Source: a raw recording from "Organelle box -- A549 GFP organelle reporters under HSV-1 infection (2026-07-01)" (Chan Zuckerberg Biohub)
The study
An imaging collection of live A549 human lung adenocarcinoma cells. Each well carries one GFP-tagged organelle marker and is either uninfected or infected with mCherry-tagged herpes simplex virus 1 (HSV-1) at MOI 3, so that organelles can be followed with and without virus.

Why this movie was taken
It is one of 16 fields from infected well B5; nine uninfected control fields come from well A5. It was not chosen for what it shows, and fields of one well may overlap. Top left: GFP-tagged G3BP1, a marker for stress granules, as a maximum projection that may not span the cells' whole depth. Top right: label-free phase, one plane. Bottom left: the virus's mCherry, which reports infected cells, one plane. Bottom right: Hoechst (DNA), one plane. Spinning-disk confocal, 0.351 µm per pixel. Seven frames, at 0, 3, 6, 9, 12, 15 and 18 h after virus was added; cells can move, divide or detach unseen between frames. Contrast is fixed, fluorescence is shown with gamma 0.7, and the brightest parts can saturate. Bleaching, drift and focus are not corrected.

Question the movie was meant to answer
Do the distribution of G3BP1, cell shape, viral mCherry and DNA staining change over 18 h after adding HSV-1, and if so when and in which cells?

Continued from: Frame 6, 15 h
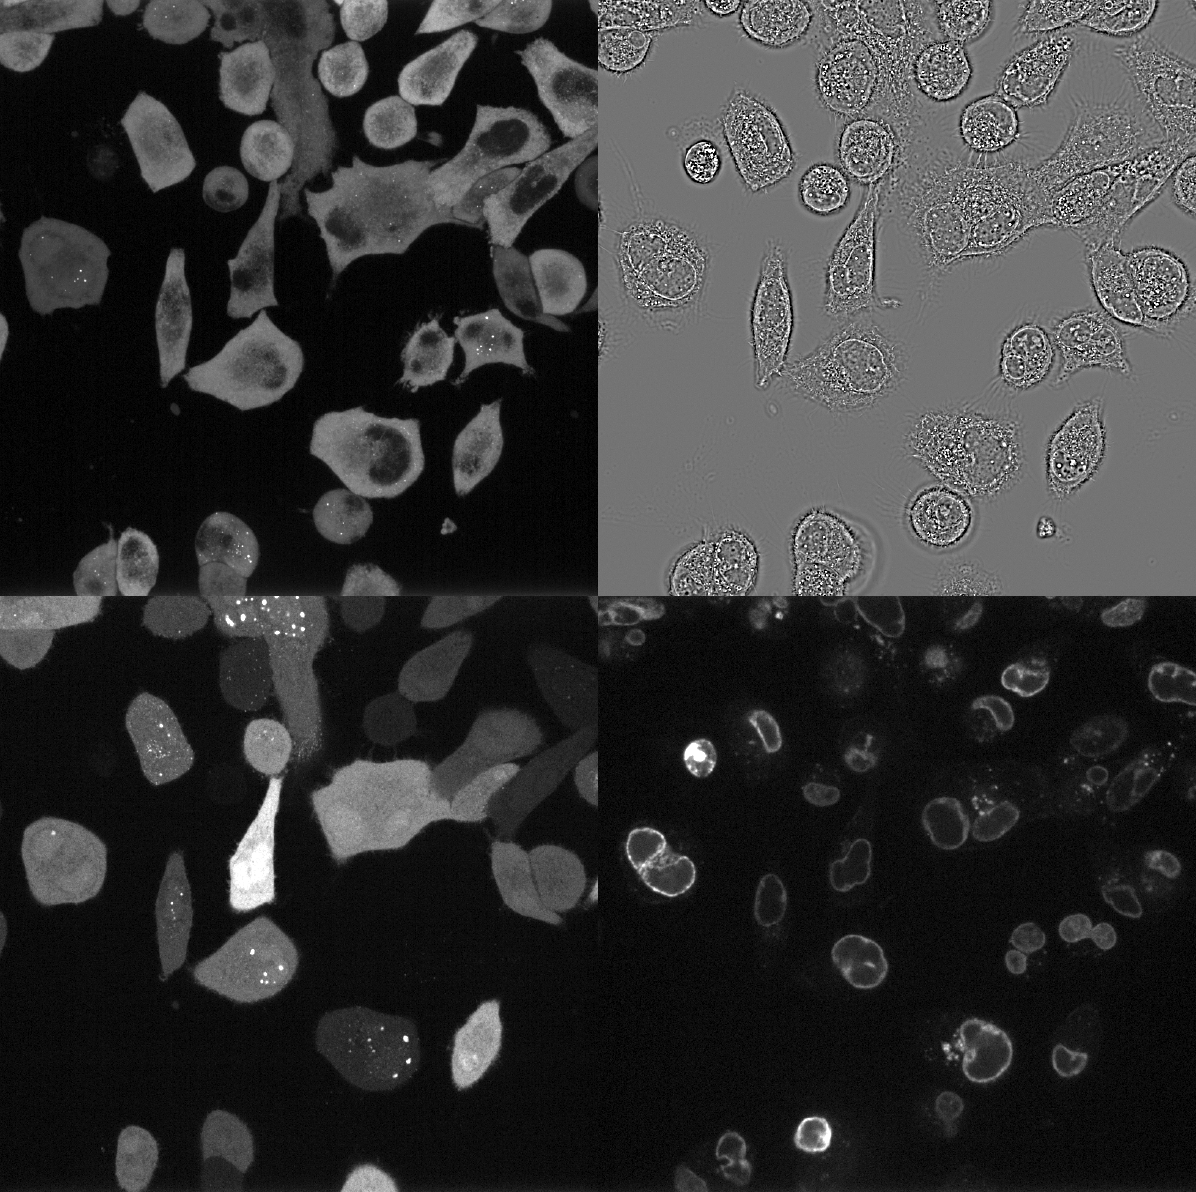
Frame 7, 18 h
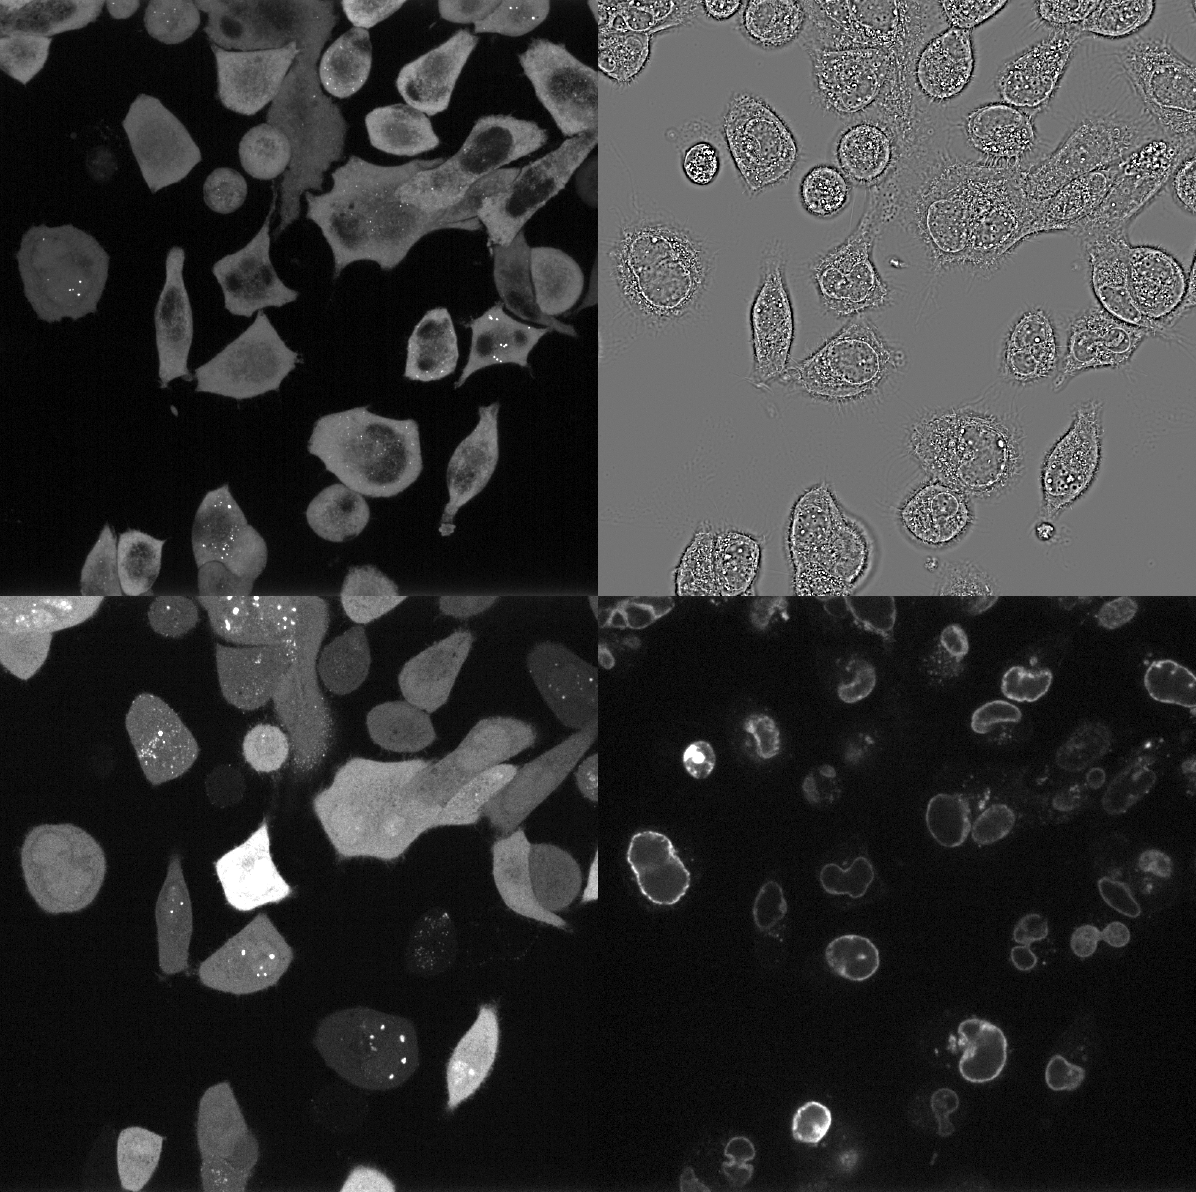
Infection is still progressing, and most cells remain attached, with no obvious lysis. Several rounded upper-right cells have flattened into oval, teardrop or angular forms as their mCherry rose, which again separates early rounding from terminal collapse. The saturated central cell has shortened and broadened into a four-sided shape, while the left cell has become rounder.

Small mCherry puncta remain numerous and clustered in the upper-left cell, possibly virions or tagged protein gathering at assembly membranes. They also now fill one of the two right-hand G3BP1-punctate cells, over weak diffuse signal. Its paired nuclei have changed from filled to rimmed since 15 h, which favours late-starting infection over uptake of virus or debris. Small G3BP1 puncta have returned in it. Its partner keeps coarse G3BP1 puncta, filled nuclei and no clear reporter.

The rounded lower cell now shows its first weak mCherry as its G3BP1 puncta fade, consistent with, but not proof of, viral suppression. Puncta persist in the mCherry-positive bottom cell, so reporter and puncta can coexist. Most strong reporters stay largely smooth. Hoechst rims persist, and the left cell's two chromatin outlines now look like one lobed contour, perhaps through nuclear rearrangement or a focus shift.

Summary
HSV-1 expresses its genes in the host nucleus and remodels chromatin and cell shape, while G3BP1 shows whether stalled mRNA condenses into stress granules. At 0 h most A549 cells are spread, with dispersed cytoplasmic G3BP1 and no detectable mCherry. By 3 h several have contracted, and by 6 h many are rounded, although only three show clear faint reporter and about three more a trace. Covered area falls from 61% at 0 h to 36% at 9 h, whereas two uninfected fields grew to over 80% by 18 h, with dividing cells. By 9 h expression has strengthened and reached more cells, and several positive cells re-spread. Hoechst moves to nuclear rims around dim interiors, probably because replication compartments displace chromatin. From 12 to 18 h expression reaches most cells unequally, mCherry puncta form in more cells, and the large lower cell's nucleus enlarges. G3BP1 stays mostly dispersed; puncta favour reporter-negative cells at 6–9 h but also occur in positive cells later. Most cells remain attached at 18 h without obvious lysis. One cell already rounded at 0 h probably died by apoptosis.

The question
Mostly yes. mCherry clearly rises, from three clear and about three trace cells at 6 h to most cells by 15–18 h. Shape changes first, with contraction at 3 h, widespread rounding at 6 h and partial re-spreading from 9 h. Two uninfected fields show no such retraction, which ties it to the infected well. Hoechst changes from filled nuclei at 0 h to hints of rims at 6 h, clear rims in several positive cells at 9 h and more at 15 h; controls keep filled nuclei. G3BP1 distribution changes little overall. Puncta stand out in a few cells, but specks across the field are no more numerous than in controls, and one uninfected cell filled with puncta at 15 h, so they cannot be assigned to infection. Mean G3BP1 signal falls by about a third, against 10–16% in controls; reduced host protein production could contribute, as could shape change or bleaching. Three-hour gaps and one control well limit cause.

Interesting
1. Rounding precedes clear reporter and partly reverses as expression rises. Entry or early viral products may transiently weaken adhesion. The reversal is clear in individual cells, its cause uncertain; the spread controls make routine handling unlikely, but not an effect of the virus inoculum. UV-inactivated virus and mock inoculum, imaged every ten minutes with an actin or adhesion marker, would separate these.

2. G3BP1-punctate cells tend to report late. The rounded lower cell and one right-hand cell first show reporter at 18 h, while the other right-hand cell keeps puncta, filled paired nuclei and no reporter. A stress response may delay the virus, or late infection may simply allow puncta. Confidence is low, from three cells, and the bottom cell gained puncta after its reporter appeared. Staining for ICP4, phospho-eIF2α and poly(A) RNA, and repeating in PKR- or G3BP1-knockout cells, would help.

3. In the central cell from 12 h and the large lower cell from 15 h, coarse mCherry bodies overlie Hoechst-rimmed nuclei. They could be intranuclear assembly sites or aggregates of the tagged protein, whose identity is not given. Overlap is fairly clear, nuclear location moderately likely. Z-stacks with lamin, capsid and ICP8 staining, plus electron microscopy, would test this.

